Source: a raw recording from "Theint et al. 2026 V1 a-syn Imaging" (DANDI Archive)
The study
Lewy body dementias involve alpha-synuclein aggregates in cortical neurons and impaired visual perception. The authors injected primary visual cortex (V1) of Thy1-jRGECO1a mice with alpha-synuclein pre-formed fibrils, which seed aggregates, or a control solution, and imaged the awake mice through a cranial window over the following months.

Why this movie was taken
It is one of many recordings collected to compare spontaneous and visually evoked activity. This head-fixed mouse faces a black screen, with no visual stimulus, 6 months after injection; the file does not say which injection it received. Upper layers of V1 are imaged with jRGECO1a, a red calcium indicator that brightens in neurons and their processes when they fire; it does not report aggregates. Left: fluorescence. Right: rise above baseline (dF/F against each pixel's 30th percentile in this clip, 0 to +68%, smoothed, dim pixels damped); faint flickering grain is photon noise. The clip is a 59.6 s excerpt, 150 frames, about 0.4 s apart, each averaging four raw frames taken at 10 Hz, so fast events are blurred. Pixels are 1.1 µm. Frames were rigidly aligned; motion in depth remains and bleaching is uncorrected. Orientation may be rotated or mirrored.

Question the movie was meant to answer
What spontaneous activity occurs in this field without visual stimulation, where and when, and, across the collection, does alpha-synuclein pathology affect it?

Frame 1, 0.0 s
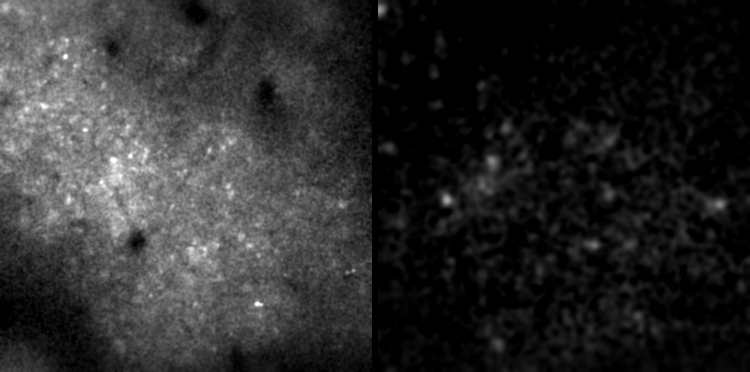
This field is a patch of upper-layer visual cortex in an awake mouse, where Thy1-driven jRGECO1a sits mainly in excitatory pyramidal neurons. Few cell bodies can be made out. Most of the signal comes from a fine, granular neuropil, probably a mesh of dendrites and axons, including apical branches from deeper cells. Small dark, unlabelled holes are probably vessels diving through the tissue, while the broad dim margins may lie under surface vessels or outside the labelled layer.

When a pyramidal neuron fires, voltage-gated channels admit calcium, which binds the indicator and brightens it. The signal fades fast once spiking stops: the half-decay is 110 to 180 ms in visual cortex of Thy1-jRGECO1a mice [PMC6181368], so one 0.4 s frame can span most of a fall. Synaptic input can also raise calcium locally in dendrites. With a black screen, activity should reflect recurrent cortical, thalamic and arousal-related drive. Alpha-synuclein aggregates could disturb that drive, but this clip alone cannot show it, since the injection is unknown.

At this moment the network is mostly quiet. Calcium is modestly raised in a few compact spots, probably single processes or small cell profiles, and in a faint haze of neuropil around two of them. The brightest resting puncta mostly show no matching rise, so their brightness reflects standing indicator, perhaps partly lysosomal accumulation as known for jRGECO1a [PMC4846379], rather than firing now.

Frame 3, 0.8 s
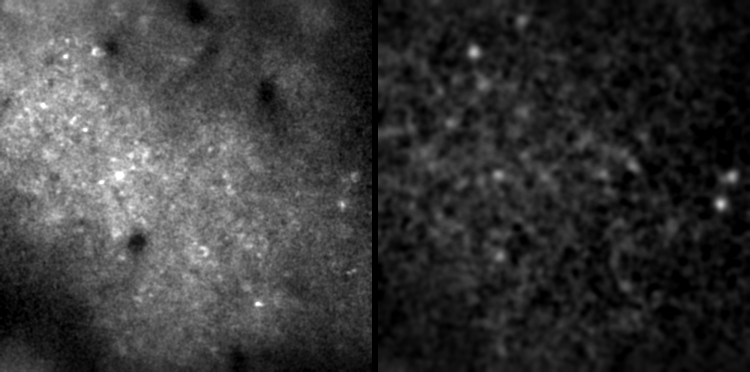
A few small neuronal elements rise in calcium together within one frame, over a network that otherwise stays quiet. A profile beside the upper vessel brightens abruptly at 0.4 s and is already fading by 0.8 s, as expected if a short spike burst admits calcium that is then pumped and buffered away. Two neighbours at the far flank hold their signal longer. One was already slightly raised and strengthens, and the other joins it. They could be parts of one neuron or two co-active ones.

A small ring-like profile, perhaps a cell with a dim nucleus, appears only at 0.4 s. The puncta around it also change, so a brief depth shift could have brought it into view, and it is weak evidence of firing. The neuropil haze is slightly higher and more widespread at 0.8 s, which could be weak shared input or the same motion. The brightest lower punctum still shows no clear rise, supporting standing indicator there.

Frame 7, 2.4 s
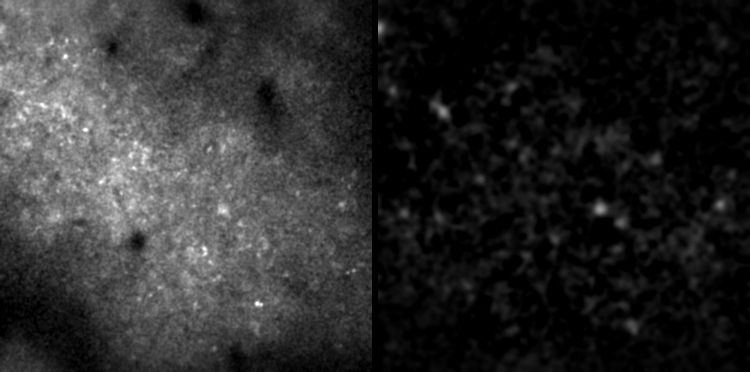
Firing stays sparse and passes between separate small elements rather than sweeping the network. The clearest case is a profile just beneath the persistent bright lower punctum. It brightens sharply at 1.2 s, then fades through 1.6 and 2.0 s to a trace, a fast rise and slower fall that fits a brief spike burst followed by calcium clearance. The punctum itself does not follow, so it still looks like standing indicator. A small element in the upper tissue peaks at 1.2 to 1.6 s and then declines, and a compact central profile, perhaps a small cell or thick dendrite, rises at 2.0 s and is still raised at 2.4 s.

The tissue also shifts in depth: the brightest central punctum vanishes after 0.8 s and a thin vessel-like line appears. This weakens the earlier reading that the profile beside the vessel faded purely by calcium clearance, and makes the elongated profile emerging from 1.6 s ambiguous. The lower neuropil haze at 2.4 s could be less shared input or the same motion.

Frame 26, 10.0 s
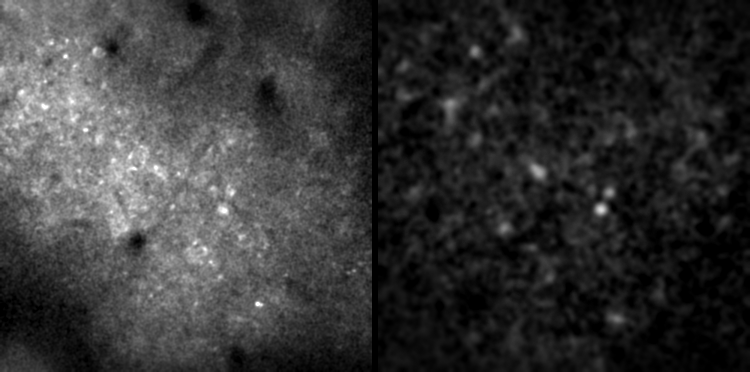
Activity stays sparse and mostly asynchronous: small elements take turns and no wave or field-wide burst appears, but one neuron fires far more often than the rest. The compact central profile seen at 2.4 s is intensely bright at 4.0 to 4.4 s and again at 5.2 to 5.6 s, raised at 7.6 s, and bright from 9.2 to 10.0 s. It is near rest at 4.8, 6.8 and 8.8 s. It returns to the same place each time while the fine tissue structure around it hardly changes, so repeated spike bursts with calcium cleared in between explain it better than depth motion. At about 11 µm across, it is probably a small cell body.

Other elements fire less. A profile in the vessel-side flank is raised only at 6.4 s, and one near the lower margin at 4.4 to 4.8, 6.0 to 6.4 and 8.4 s. A second central profile fires at 5.2 s and from 7.2 to 8.4 s, and is weakly raised again at 9.6 to 10.0 s. A neighbour joins it at 8.4 s, when a cell at the upper flank's edge also fires strongly.

The profile beside the upper vessel that fired at 0.4 s is raised again at 5.6 to 6.0 s and weakly from 9.6 s. Haze is lowest at 2.8 and 7.6 s, perhaps reflecting fluctuating shared input or motion.

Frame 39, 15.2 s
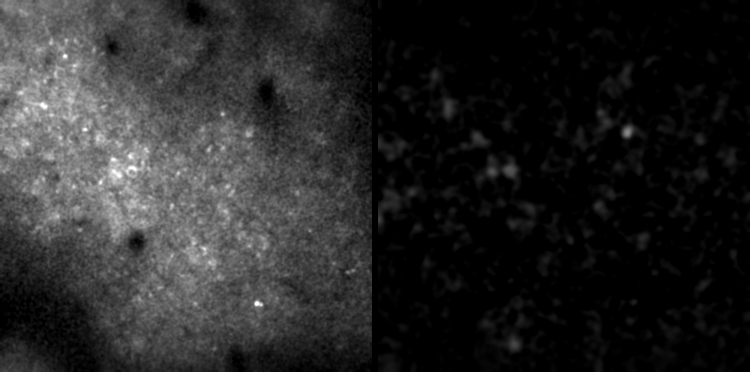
The network keeps firing sparsely, with different small elements taking turns. The clearest event is in one of two touching ring-like profiles below the centre, whose calcium rises strongly at 12.8 s, is still slightly raised at 13.2 s and is back near rest by 13.6 s. Its resting outline is visible beforehand, so firing explains this better than motion. It is about 13 µm across with a dim middle, as expected for a cell body, since jRGECO1a is largely kept out of the nucleus, and a short spike burst would give this time course.

The repeatedly bursting central profile stays raised from 10.0 to 11.2 s, drops out at 11.6 to 12.0 s, rises again at 12.4 s, peaks at 13.2 s and is nearly lost by 14.4 s. It disappears and returns in place among neighbours that remain visible, which favours repeated bursts over depth motion.

Other elements fire briefly: several in the upper flank at 10.8 s, one near it at 11.2 to 12.0 s, two well-separated ones together at 12.4 s, one in the upper flank and one near the dim margin, and one at the far side at 14.4 s. By 14.8 to 15.2 s few cells are active and the haze has fallen across the field by a few per cent. The fine structure hardly changes as it falls, so a depth shift is not the obvious cause, but such a frame-wide change cannot be assigned to neuropil input alone.

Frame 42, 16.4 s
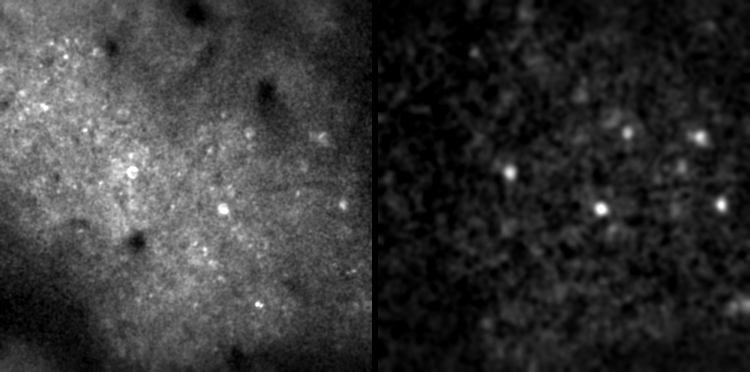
Several separated neuronal elements are now active nearly together, after a lull around 15 s in which almost nothing fired. One in the flank beyond the large upper vessel begins to rise at 15.6 s and climbs through 16.4 s, and a second, farther out, follows from 16.0 s. The compact central profile that burst repeatedly earlier is only weakly raised at 15.6 s, then jumps at 16.4 s, as a spike burst would produce. A ring-like profile across the field brightens in the same frame. Its outline was already visible at 15.2 s, so firing in a cell body is plausible.

Another element below the upper vessel stays raised throughout, so it was not recruited by this episode. Haze also recovers across the field from 16.0 s. Together these could reflect a brief shared drive, perhaps arousal or movement. However, only about five elements are raised at once, a number that independently firing cells could reach by chance, as some earlier frames did. The fine tissue structure changes little between 15.2 and 16.4 s, so depth motion is probably not the main cause.

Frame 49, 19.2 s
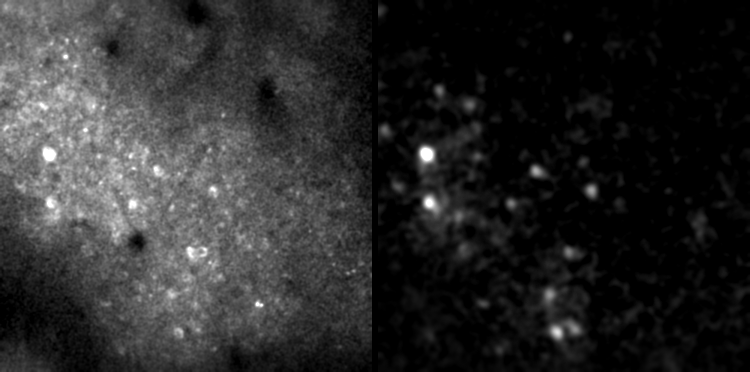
The group active at 16.4 s proves brief, and a different set of neurons then becomes active one after another. The ring-like profile is lost by 16.8 s and the central one falls by roughly half, while the farther-flank element fades more slowly. Calcium clearance fits, since this fast indicator can lose half or more of its signal in one frame.

After weaker activity at 17.2 s, a central element close to the repeatedly bursting one rises at 17.6 s, is strong from 18.0 to 18.8 s, and declines by 19.2 s. A neighbour about 65 µm away joins it from 18.0 s, the same two that rose together at 8.4 s. A third, beside the lower vessel, is strong only at 18.8 s. Two profiles near the opposite dim margin then dominate at 19.2 s, with local neuropil haze, while elements near the lower margin are also active.

These staggered rises and decays argue against one depth shift causing everything, and suggest overlapping spike bursts in a loosely co-active group, perhaps under shared drive. The activity moves across the tissue, but too few elements take part to establish a travelling wave. The paired ring below the centre sharpens with little calcium rise, so refocusing could explain it.

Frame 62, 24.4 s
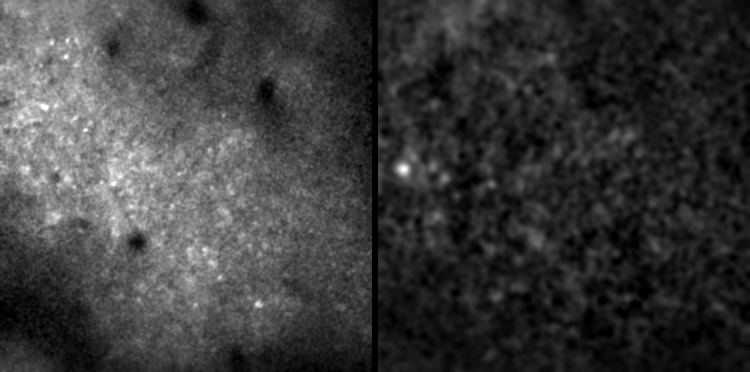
The network returns to sparse turn-taking, with some neuronal elements firing again after calcium has cleared. The two profiles near the dim margin that dominated at 19.2 s fade by 20.0 s and are lost by 20.8 s. The upper one then reappears weakly at 21.6 s, is strong at 22.8 s and is gone by 23.6 s. A nearby element fires at 21.2 s, eases, and peaks again at 22.8 s, so the two may share some input.

One member of the paired ring below the centre brightens at 20.8 s with two neighbours, and again at 23.2 to 23.6 s. It is not the member that fired at 12.8 s, so these touching cells burst independently. Its outline persists between events, so firing in a cell body now looks likelier than the refocusing suggested earlier.

At 24.4 s compact activity is nearly confined to one profile beside the dim margin, while haze rises across the field, by 7 to 9% in labelled tissue. Diffuse synaptic or axonal drive, perhaps arousal-related, could do this without recruiting many somata here. However, the dim margin outside the labelled tissue brightens too, and puncta and rings blur, so a depth shift or other frame-wide change is at least as plausible.

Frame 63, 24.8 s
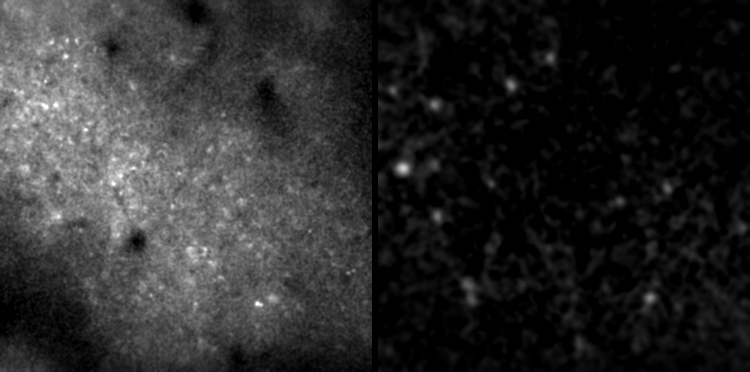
The haze seen at 24.4 s collapses across the field within one frame, while puncta and the ring-like outlines below the centre sharpen again. The speed alone does not settle the cause, because this indicator can lose most of a brief calcium signal in 0.4 s. What favours a brief depth shift, or another frame-wide change, over arousal-related drive is that the fine tissue structure at 24.4 s was less like its neighbours and that the haze extended into the dim, unlabelled margin. The structure only partly returns to its earlier pattern. The rings return with almost no calcium rise, which also fits refocusing.

The profile beside the dim margin stays strongly raised through this change, so its calcium signal is probably real and reflects recent or continuing firing. A close neighbour fades. Several separated small elements now stand out: a few in the upper tissue, a pair near the dim lower margin and one beside the persistent bright lower punctum. Some were faintly raised already. They could be sparse co-active neurons or processes, but because they emerge as the tissue refocuses, their synchrony is weak evidence of shared input.

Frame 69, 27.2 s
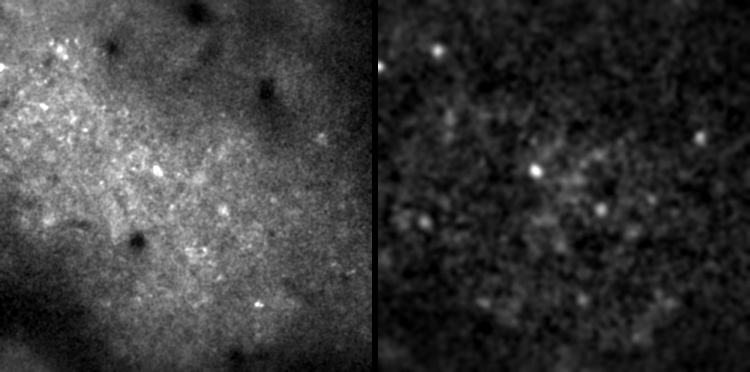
After a lull at 25.2 to 25.6 s, the network enters a denser bout in which neuronal elements in the central tissue fire in quick succession. The profile beside the dim margin largely loses its signal by 25.2 s, consistent with calcium clearance after firing stops. One central element then rises at 26.0 s but is lost by 26.4 s, when the compact central profile that burst repeatedly in the first 17 s becomes strongly active again; it stays high at 26.8 s and fades by 27.2 s, the time course of a short spike burst.

Two elements in the upper flank brighten at 26.8 s and remain raised. At 27.2 s the other central profile, last active at 18.0 to 19.2 s, jumps in the same place as before, so renewed firing is likely. Recruitment is staggered and scattered. Shared recurrent or arousal-related drive is plausible but unproven.

Haze rises slightly at 26.4 s, collapses at 26.8 s and returns more strongly at 27.2 s. A reversal at this speed is possible for neuropil calcium with this fast indicator, and the fine structure changes little at 27.2 s, so neither shared input nor a frame-wide brightness change can be excluded. The repeatedly bursting central cell stays bright throughout, and the paired ring below it remains visible, so its rise more securely reflects firing.

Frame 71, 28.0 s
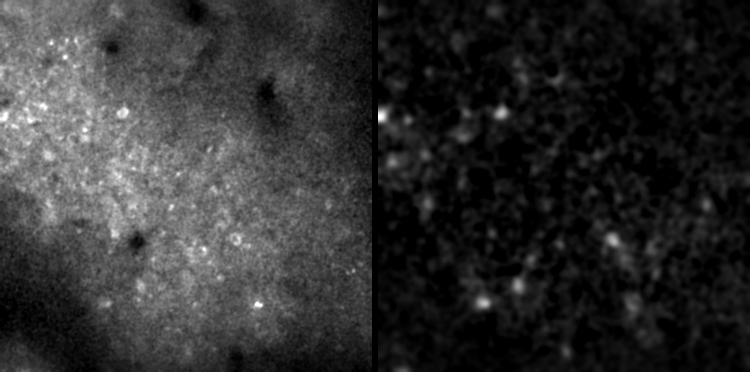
The dense central bout breaks up, and calcium signal moves to a different scattered set of neuronal elements. The profile above centre that jumped at 27.2 s is weaker by 27.6 s and lost at 28.0 s, which fits a short spike burst followed by clearance. The two upper-flank elements lose nearly all their signal in one frame. That is at the fast end of falls in this clip but within reach of an indicator whose half-decay in visual cortex is 110 to 180 ms [PMC6181368].

The most credible new activity is a pair near the dim lower margin: one member was faintly raised at 27.2 s, and both build up by 28.0 s. A ring-like profile in the upper tissue, about 13 µm across and so probably a cell body, also rises steadily over two frames, while another element near the lower edge is bright only at 27.6 s.

At 28.0 s the haze drops as ring outlines sharpen, including one below centre that was not evident before. Refocusing may contribute to these rings' apparent rises, but the overall tissue structure changes little here, so most of this turnover probably reflects different neurons firing.

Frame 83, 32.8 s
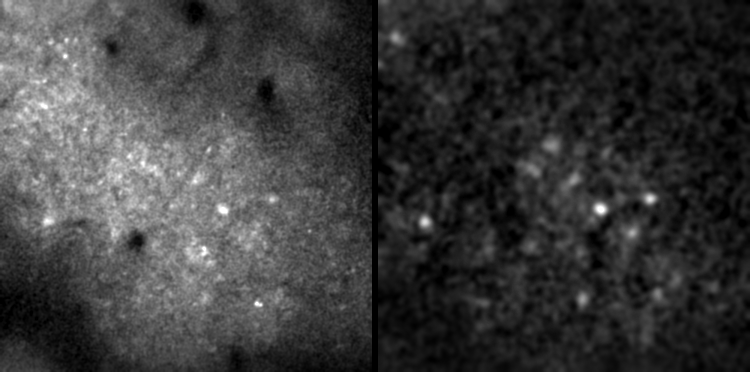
The network keeps firing sparsely, with identifiable cells bursting in turn. The most active is the ring-like profile in the upper tissue. It is intensely bright at 28.4 s, weak at 28.8 s, bright again at 29.6 s as its dim centre fills in, and bright a third time at 30.8 s before fading. Its ring is visible between events, so repeated firing in one cell body is much likelier than the refocusing suggested at 28.0 s. One member of the paired ring below centre fires at 30.4 s and fades through 31.2 s. Near the lower margin, one member of the pair decays slowly to about 30.4 s while its partner is lost by 29.6 s, so they are not locked together. Near the dim margin, the lower of the two profiles that dominated at 19.2 s is active again from 30.8 to 32.4 s.

Two neighbouring rings are raised together at 32.0 s and one persists at 32.4 s. At 32.8 s rings disappear, fine puncta blur and haze rises widely, so a depth shift is likely. The bright compact profile near the centre is nevertheless in the place of the repeatedly bursting cell, was already rising at 32.4 s, and so is probably firing. A profile by the dim margin also lies where a cell fired at 5.2 and 16.8 s.

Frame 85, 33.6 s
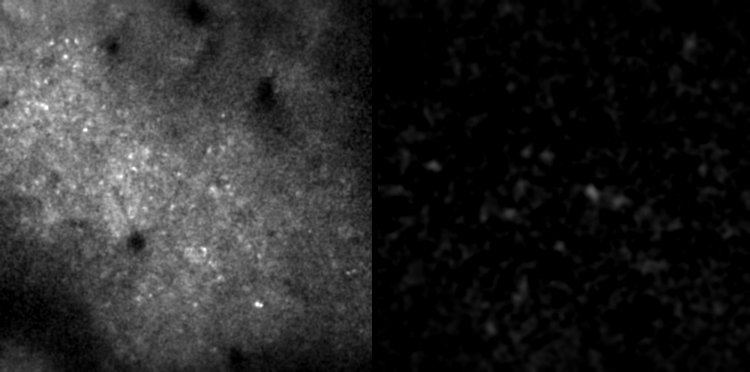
Activity falls to almost nothing over 0.8 s, as brief firing ends and the tissue moves back through focus. The two brightest compact profiles of 32.8 s near the centre are lost by 33.2 s, and haze falls stepwise to almost nothing by 33.6 s. Loss within one frame does not need a change of plane, since this indicator can lose most of its signal in 0.4 s once spiking stops. One of the two sits where a cell burst repeatedly earlier in the clip, so a short burst followed by clearance is the better reading there. Fine puncta also sharpen and a thin line appears near the upper vessels, so refocusing probably explains much of the haze.

A separate element just above the central one is strong at 33.2 s and keeps a weak trace at 33.6 s, as does a smaller one below it. The former lies in the place of the neuron active from 17.6 to 19.2 s, so renewed firing is likely. The profile by the dim margin falls to about half at 33.2 s before disappearing, also as clearance would give. The persistent lower punctum stays bright without a calcium rise, again supporting standing indicator.

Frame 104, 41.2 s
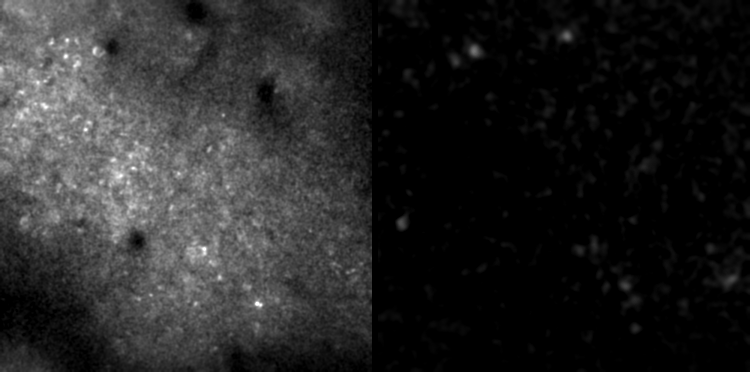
The network enters its quietest stretch so far: between 33.6 and 41.2 s usually only one to three elements are raised at a time, each briefly. A ring-like profile next to the lower vessel fires weakly at 34.0 s, and one in the upper flank fires strongly at 35.2 s and is fading by 35.6 s.

The clearest event is in the ring-like profile beside the small upper vessel, probably a cell body, and the place of the very first event in the clip. It is faintly raised at 37.6 s, strong at 38.8 s, peaks at 39.2 s, and falls through 40.0 s to near rest at 40.4 to 40.8 s, with a weaker return at 41.2 s. More than a second of raised calcium outlasts the decay of one short burst, so a train of spikes or several bursts is plausible, but the signal is not continuous. The fine tissue structure is stable through this stretch, so depth motion probably does not create the event.

Elsewhere, several elements in the upper flank rise weakly at 36.0 s, one beside the lower vessel is prominent at 37.6 s, and another near the lower margin at 40.0 s. Most neurons here are simply silent, perhaps because shared drive has waned, although pupil or movement was not recorded to test that.

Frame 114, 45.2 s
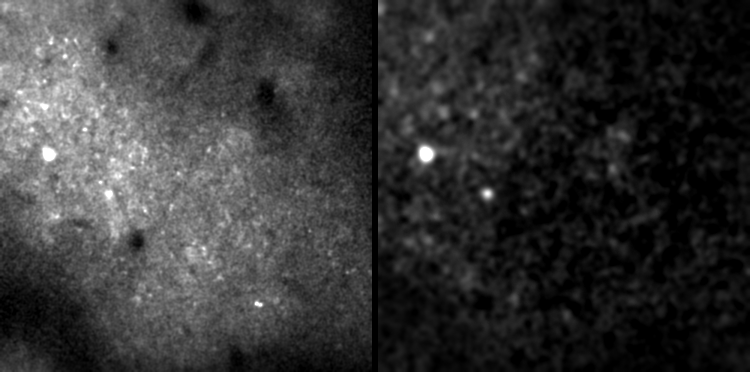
The quiet spell is broken at 45.2 s by a compact profile near the dim margin, which goes from inconspicuous at 44.8 s to intensely bright. It sits in the place of the cell that fired at 12.4, 19.2 and 22.8 s, and at roughly 15 µm across it is soma-sized, so a vigorous burst in a recurrently active neuron is the best reading. A smaller profile toward the lower vessel, already slightly raised at 44.8 s, rises with it, and this co-activity may reflect shared input. The tissue structure changes somewhat in the same frame, so a depth shift may add to the brightness.

Before this, an element near the lower margin is raised from 42.0 to 42.8 s and lost by 43.2 s. The paired-ring member that fired at 12.8 s fires again at 44.0 s. A far-side ring and an upper-flank element both strengthen from 44.0 to 44.4 s, then fade. The ring beside the upper vessel is gone at 42.4 s, raised at 42.8 and 43.2 s and gone again, so its activity comes in separate episodes.

Haze at 42.0 s ends at a straight edge, which must be an imaging artefact rather than a calcium pattern; the flank haze at 45.2 s is strongest in the upper tissue and cannot be assigned to neuropil input alone.

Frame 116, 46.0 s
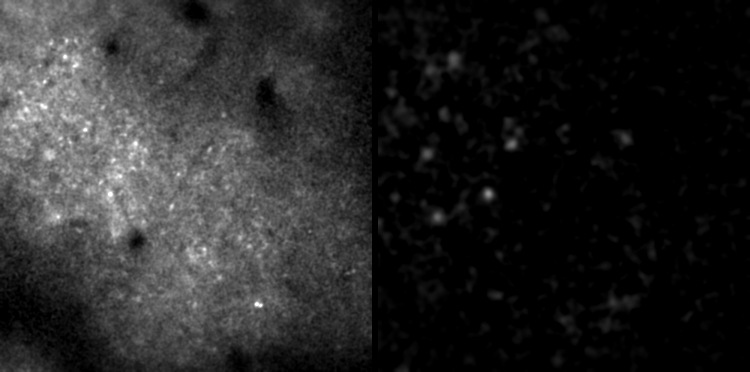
The strongly active flank cell now clears its calcium in steps, which makes a genuine spike burst the better reading of its sudden appearance at 45.2 s. It is still clearly raised at 45.6 s and only weakly raised at 46.0 s, always in the same place, as expected if firing stopped and pumps and buffers took calcium back down. A bright cell drifting out of focus could mimic this, so motion is not excluded.

Its smaller partner behaves differently: it is almost lost at 45.6 s and moderately raised again at 46.0 s. The two are therefore not locked together, and a second short burst or a brief depth shift could explain the rebound.

Firing otherwise returns to weak, scattered turn-taking. One central element rises at 45.6 s and persists, and another near the dim flank margin appears at 46.0 s. Neuropil haze drops across most of the field within one frame and lingers only in the upper flank, a change that again suggests motion as well as waning input.

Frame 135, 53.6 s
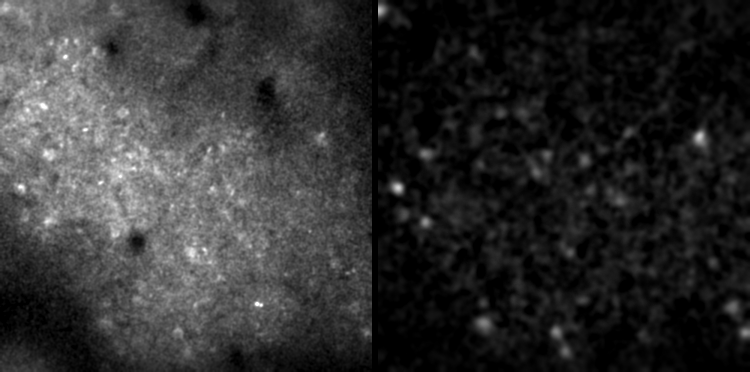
The quiet spell ends in a clear population episode: from two or three active profiles at 46.0 s, the field rises to about seven at 46.8 s and 11 to 15 at 47.2 to 48.0 s, then falls back to about six by 48.4 s. That overlap is more than independently firing cells would be expected to reach, so a brief shared drive, perhaps arousal-related, is likely. Three neighbours near the dim margin belong to it, raised together at 47.2 s and lost by 48.4 s.

The soma-sized element beyond the large upper vessel is recruited in the same episode but behaves differently. It is raised at 47.2 s, strong by 47.6 s, and stays raised until 53.6 s, more than six seconds, so continued spiking is probable. Another, near the lower far edge, fires in separate bursts at 49.6, 50.8, 52.4 and 53.2 s. Both seem to dip at 51.2 s, but the whole frame dims then by about a tenth with the fine structure unchanged, and the first cell still stands well above its surroundings, so this is not a depth shift and only partly a real fall.

An upper-flank cell fires strongly at 49.2 s. A central element also bursts at 48.4 s and fades to a trace by 49.6 s. At 53.6 s the middle of the three dim-margin neighbours is raised again with a different, stronger neighbour, so this local group does not fire as a fixed unit.

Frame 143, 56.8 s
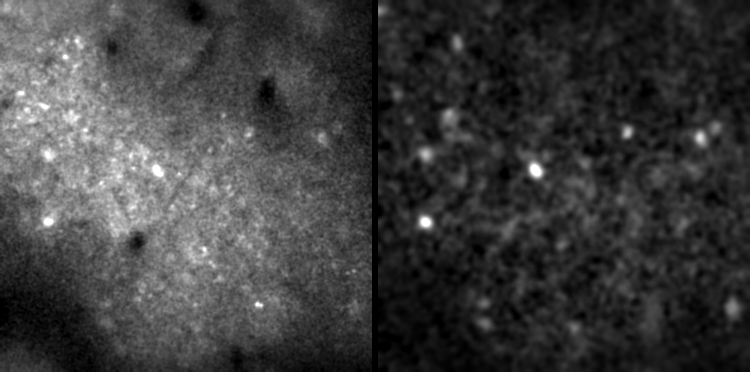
Firing builds up again, with several neurons becoming active after going quiet. Near the dim margin, the upper neighbour is intensely bright at 54.4 s, fading at 54.8 s, lost by 55.2 s and moderately raised again by 56.8 s. The lower one instead is weak at 55.2 s, strong at 55.6 to 56.0 s, weaker at 56.4 s and strong again at 56.8 s, which fits repeated spike bursts. The two therefore seem only loosely coupled.

The paired-ring member that fired at 12.8 and 44.0 s and a cell below it brighten together at 55.6 s and are lost by 56.4 s. The paired ring's outline was visible before and remains afterwards, so a short, perhaps shared burst is credible there. The element beyond the large upper vessel loses its raised calcium from 54.8 to 55.6 s and fires again from 56.0 s, ending the long active period that began at 47.2 s.

At 56.8 s a central profile jumps abruptly. It lies where a neuron fired at 8.4, 18.0 to 19.2 and 27.2 s, so a vigorous burst is likely. A thin dark line appears nearby as haze rises and the tissue structure changes, so a depth shift may contribute.

